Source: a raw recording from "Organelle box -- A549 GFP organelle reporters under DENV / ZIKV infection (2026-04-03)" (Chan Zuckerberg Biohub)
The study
Live A549 human lung adenocarcinoma cells, each well carrying one of six GFP-tagged organelle markers, were imaged in 3D every 6 h on a spinning-disk confocal, either uninfected (two wells) or infected with Dengue or Zika virus.

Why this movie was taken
It is one field of many in a systematic collection of organelle reporters under infection, not chosen for what it shows. It comes from Zika well D6 (9 fields with this marker); Dengue well C6 and uninfected wells A6 and B6 are the companions. Left panel: GFP-tagged MAP1LC3B, a marker for autophagosomes, as a maximum projection that may not span the cells' whole depth, shown with gamma 0.7 and fixed contrast; the brightest parts can saturate. Right panel: label-free phase of the same field, one plane. Scale 0.352 µm per pixel. Four frames, at 0, 6, 12 and 18 h after the first; filming began a few hours after virus was added, exact delay and dose not given. No channel reports which cells are infected. Cells can move, divide or detach unseen between frames. Bleaching, drift and focus are uncorrected. Fields of one well may overlap and are not independent replicates.

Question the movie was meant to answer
Do the distribution and brightness of GFP-MAP1LC3B, and the cells' shape and number, change over 18 h in a Zika-infected well, and if so how?

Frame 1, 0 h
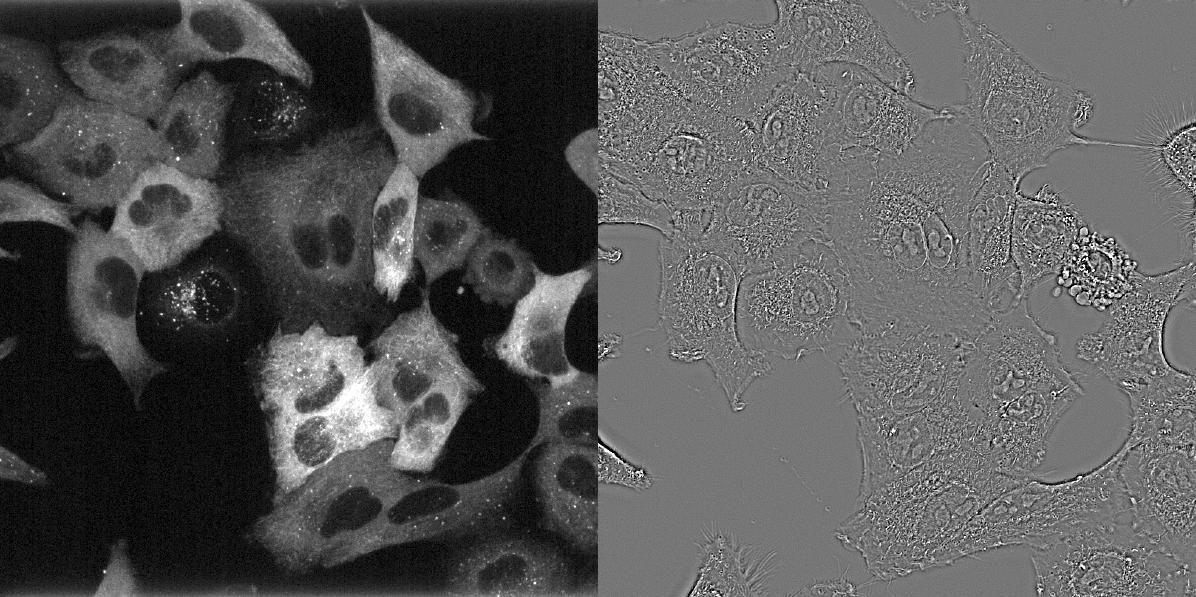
These A549 lung carcinoma cells carry GFP-MAP1LC3B, which reports autophagy through its location. Idle LC3 is diffuse in the cytosol; when autophagy starts, it is conjugated to phosphatidylethanolamine on the growing autophagosome membrane and gathers into puncta. Autophagosomes then fuse with lysosomes, where acid quenches GFP, so puncta reflect the balance of formation and clearance rather than flux itself. Zika replicates on remodelled ER; in other cells it has been reported to induce autophagy while its protease cleaves the ER-phagy receptor FAM134B [PMC13392929]. The movie asks whether that balance and cell survival shift.

At this start, hours after virus addition, most cells are spread and attached, holding LC3 mainly as a cytosolic haze around darker nuclei, with scattered puncta. Haze varies severalfold between neighbours, probably from differing expression. Two cells differ: their cytosol is almost dark, yet bright puncta crowd beside the nucleus. They may have moved much of their LC3 onto membranes, or express little reporter and show autofluorescent lysosomes; uninfected wells contain such cells too, so they do not mark infection. One cell is covered in blebs but keeps a clear nucleus and diffuse GFP; it could be dying or respreading after division, and uninfected wells also have blebbed cells. A rounded cell on retraction fibres, cut by the field's edge, holds smooth LC3 and may be in mitosis. Several nuclei are kidney-shaped or lobed and some cells look binucleate; Zika factories can indent nuclei, but uninfected A549 nuclei are also lobed, so infection cannot be assigned.

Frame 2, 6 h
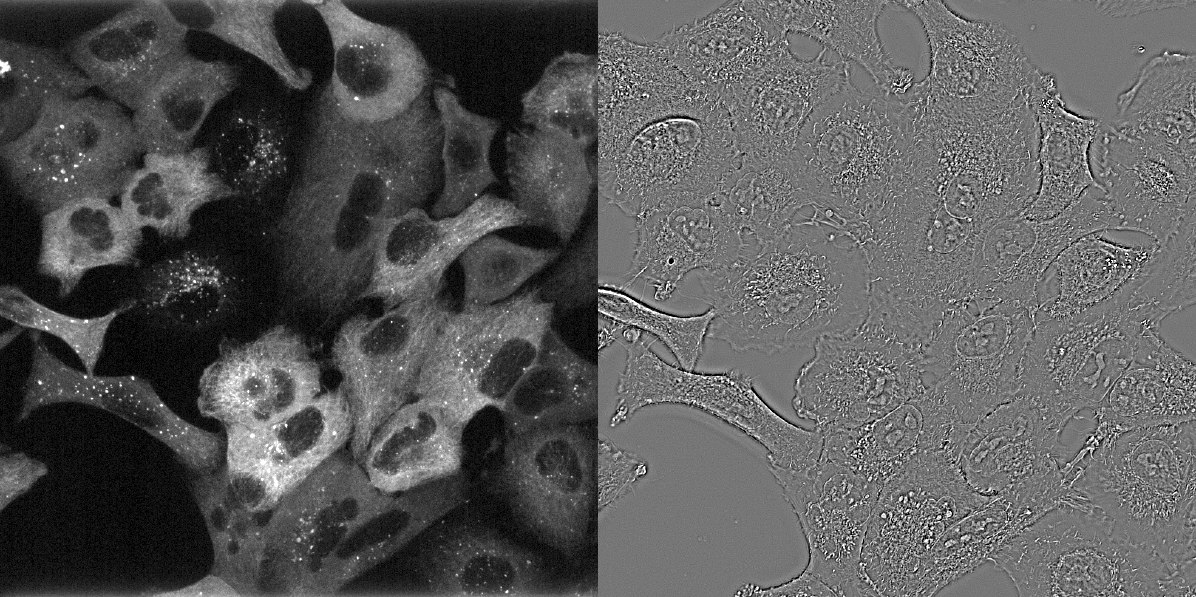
LC3 has shifted modestly toward membranes in a subset of cells, while the layer stays alive and spreads into the gaps, covering about 72% of the field instead of 61%. Several cells now carry larger or more numerous puncta, some clustered beside the nucleus, and the brightest puncta roughly double across the field, while other cells remain mostly hazy. This could mean more autophagosome formation or slower lysosomal clearance; patchy infection and ordinary growth in culture are both possible causes.

One bright cell has rounded its outline, and its LC3 radiates as fine fibres around a dark, round zone about 7 µm wide, cupped by a kidney-shaped nucleus. LC3 can bind microtubules, and in Zika-infected A549 cells microtubules form a cage around the nucleus and a one-sided replication zone [PMC13288479]; in astrocytoma cells that zone bends the nucleus into a bean [PMC8699624]. That would fit, but the zone could be a nuclear lobe, and probably the same nucleus was already crescent-shaped at the start.

The two cells with nearly dark cytosol remain flat and rich in puncta, so theirs is a stable state rather than imminent death. The blebbed cell is no longer seen; a smooth, spread cell of similar brightness lies there, so the blebbing was probably reversible. Two spread cells now lie where the rounded cell on retraction fibres stood. They may be its daughters, though one could have moved in.

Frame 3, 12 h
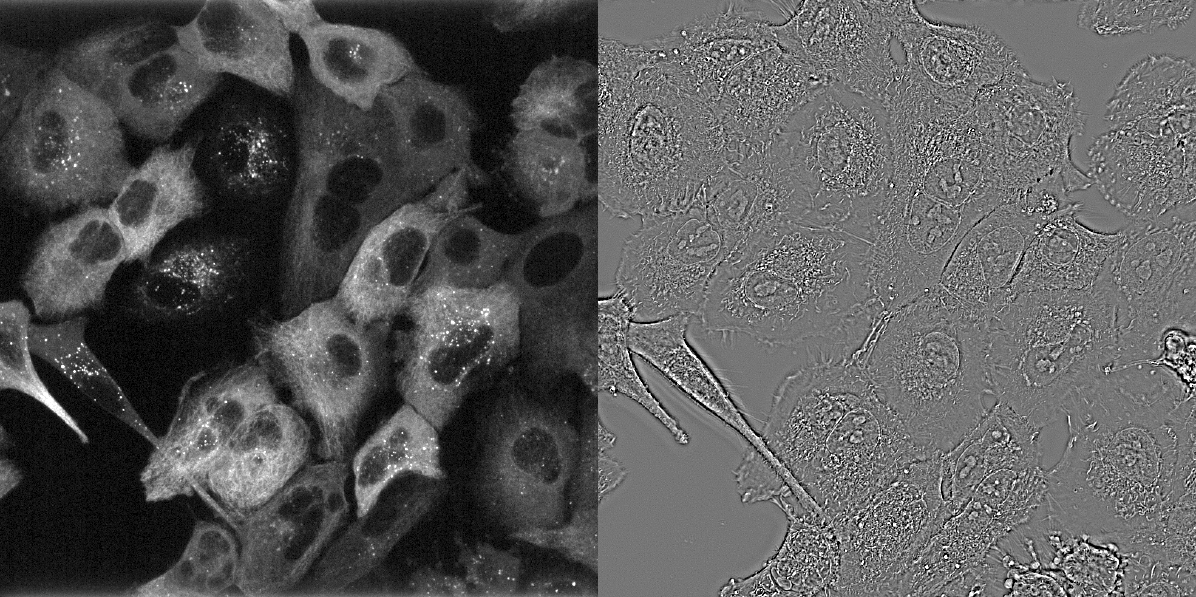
LC3 gathers further into puncta in a subset of cells, mostly beside the nucleus. One cell on the right now carries many larger puncta along its elongated nucleus, and a compact neighbour holds a cluster between its nuclear lobes. Autophagosomes normally travel along microtubules toward perinuclear lysosomes, so crowding there could mean more formation or slower clearance; many cells remain mostly hazy.

The rounded bright cell and its partner now overlap. In one, puncta sit in and around a small dark zone beside the nucleus; in the other, LC3 fibres wrap an indented nucleus, recognised by its nucleoli in phase, and the granular cytoplasm it faces. Zika-infected A549 cells build microtubule cages around nucleus and replication zone together [PMC13288479], so this modestly supports a viral compartment. LC3 fibres also run, straighter and fainter, through uninfected cells, so fibres alone do not mark infection.

Cells bordering the gap have narrowed into spindles, through retraction or migration. At the lower edge, two rounded, blebbed cells sit side by side on retraction fibres where one flat, puncta-bearing cell lay before. Both keep dim LC3 with puncta, so they are more probably daughters respreading after an unseen division than dying cells. Another rough, blebbed body at the right edge could be dying, though not demonstrably from Zika. Both dark-cytosol cells persist.

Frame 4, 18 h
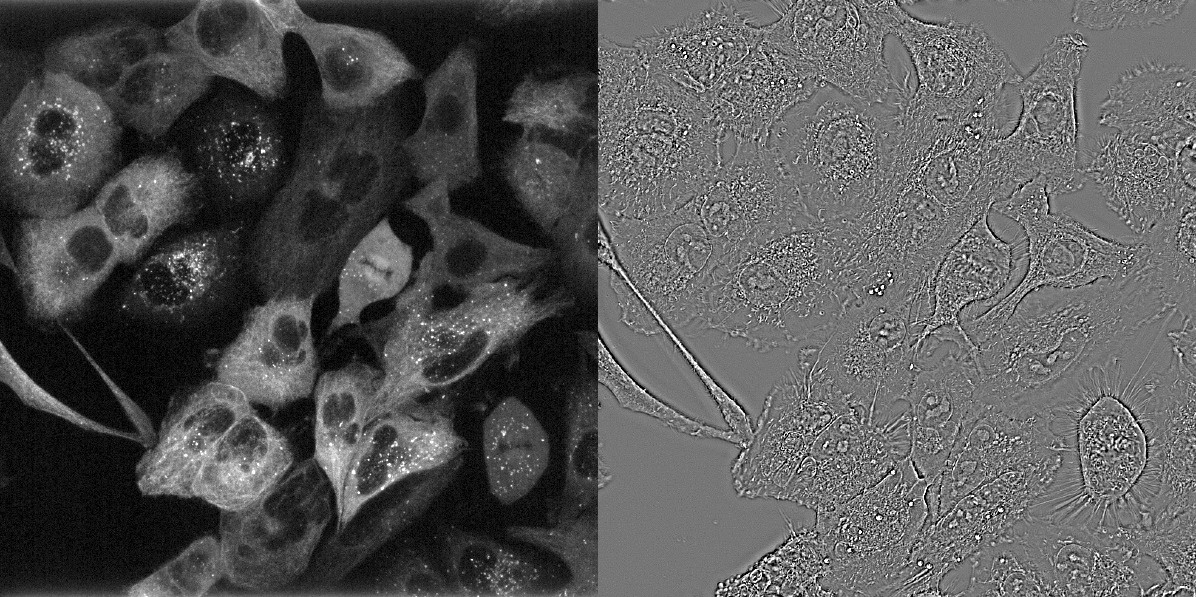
The population is still cycling, because two cells are now in mitosis. In each the nucleus has gone and a dark bar of condensed chromosomes excludes LC3. In the central one, LC3 is about one and a half times more concentrated on both sides of the bar than in the surrounding cytosol, probably on the spindle. The other has rounded up on retraction fibres, its puncta dispersed, as expected once the interphase microtubule array is dismantled.

The bright cell below the central one probably divided unseen: two similarly bright cells stand in its place, both with lobed nuclei and small satellites. These look like micronuclei from missegregated chromosomes, which Zika has been linked to in neural progenitors [PMC5180086], but uninfected A549 cells here have lobed nuclei and satellites too.

At the lower edge, two flat cells with clear nuclei and LC3 puncta have replaced the blebbed pair, which supports respreading after division. LC3 puncta increase in the compact lobed cell and around the nucleus of a cell at the left, where the brightest puncta roughly double in each, while others stay hazy. The fibre-wrapped pair and both dark-cytosol cells persist. Widespread killing is not visible by 18 h, and infection remains unassigned.

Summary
LC3 reports autophagy by moving from the cytosol onto autophagosome membranes, so its puncta reflect formation minus lysosomal clearance, not flux. At 0 h most of these cells held LC3 as haze with few puncta, while two had a nearly dark cytosol and crowded perinuclear puncta. From 6 h a subset gained larger or more numerous puncta. By 12–18 h these gathered around nuclei in several cells, while others stayed hazy, so the response was cell by cell rather than general. LC3 also outlined fibres, faintly in several cells and most strongly in a bright pair at 12–18 h, where they wrapped around the nuclear region; they are probably microtubules or other filaments binding LC3. The cells partly filled gaps by 6 h, and those at the remaining gap stretched into spindles by 12–18 h. Division continued: two cells were in mitosis at 18 h, and one flat cell at 6 h was replaced by two blebbed cells at 12 h and two flat ones at 18 h. Blebbing was therefore not a reliable sign of death, and most cells stayed attached.

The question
The movie answers partly. LC3 distribution changes: the brightest puncta rise from about 1.9 to 4.8 per 1000 µm² of cell, with the largest step by 6 h. Two other fields of this Zika well rose about 1.2- and 1.6-fold; of three uninfected fields, two rose about 1.2- and 1.7-fold and one fell by a third. The ranges overlap, so the gain here is strong but not clearly viral. Brightness differs severalfold between cells; mean LC3 over cell area falls by about a sixth, against 5–10% in the uninfected fields, but bleaching, focus, spreading and cell movement could explain that. Shape changes mainly at the gap, where cells become spindles, and in mitotic rounding. Cell number shows no collapse, but movement across the field's edges makes a count unreliable. Cover goes from 61% to about 70% and then stalls, whereas the three uninfected fields went from about 50% to 85–90%; they started sparser, so slower growth under Zika is only a suggestion. Infected cells are unmarked, so no single change can be attributed to the virus.

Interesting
1. Two cells with dark cytosol keep abundant perinuclear puncta for 18 h. Similar cells occur in an uninfected well, so infection is not needed. They may have little reporter and autofluorescent lysosomes, or LC3 held mostly on membranes. Imaging unlabelled cells, LC3 antibody with LAMP1, and lipidation-deficient GFP-LC3 (G120A) would separate these.

2. LC3 fibres encircle the nuclear region in the bright pair. Zika-infected A549 cells build microtubule cages around the nucleus and a one-sided replication zone, in about 80% of cells by 24 h in one study [PMC13288479]. Similar wrapped nuclei appear in two other Zika fields, while three uninfected fields show mainly straighter, fainter fibres. My confidence in a viral cause is low to moderate, because the comparison is by eye and bright or crowded cells show fibres best. Staining for tubulin, vimentin and NS3 or double-stranded RNA, in infected and uninfected wells, would test it.

3. Several cells have lobed nuclei from 0 h, some with small satellites later, alongside divisions. Missegregation is possible, but uninfected A549 cells show both and some dark spots could be vacuoles, so confidence in a viral effect is low. A DNA label with frames every few minutes, plus a viral marker, would show whether infected cells divide abnormally more often.

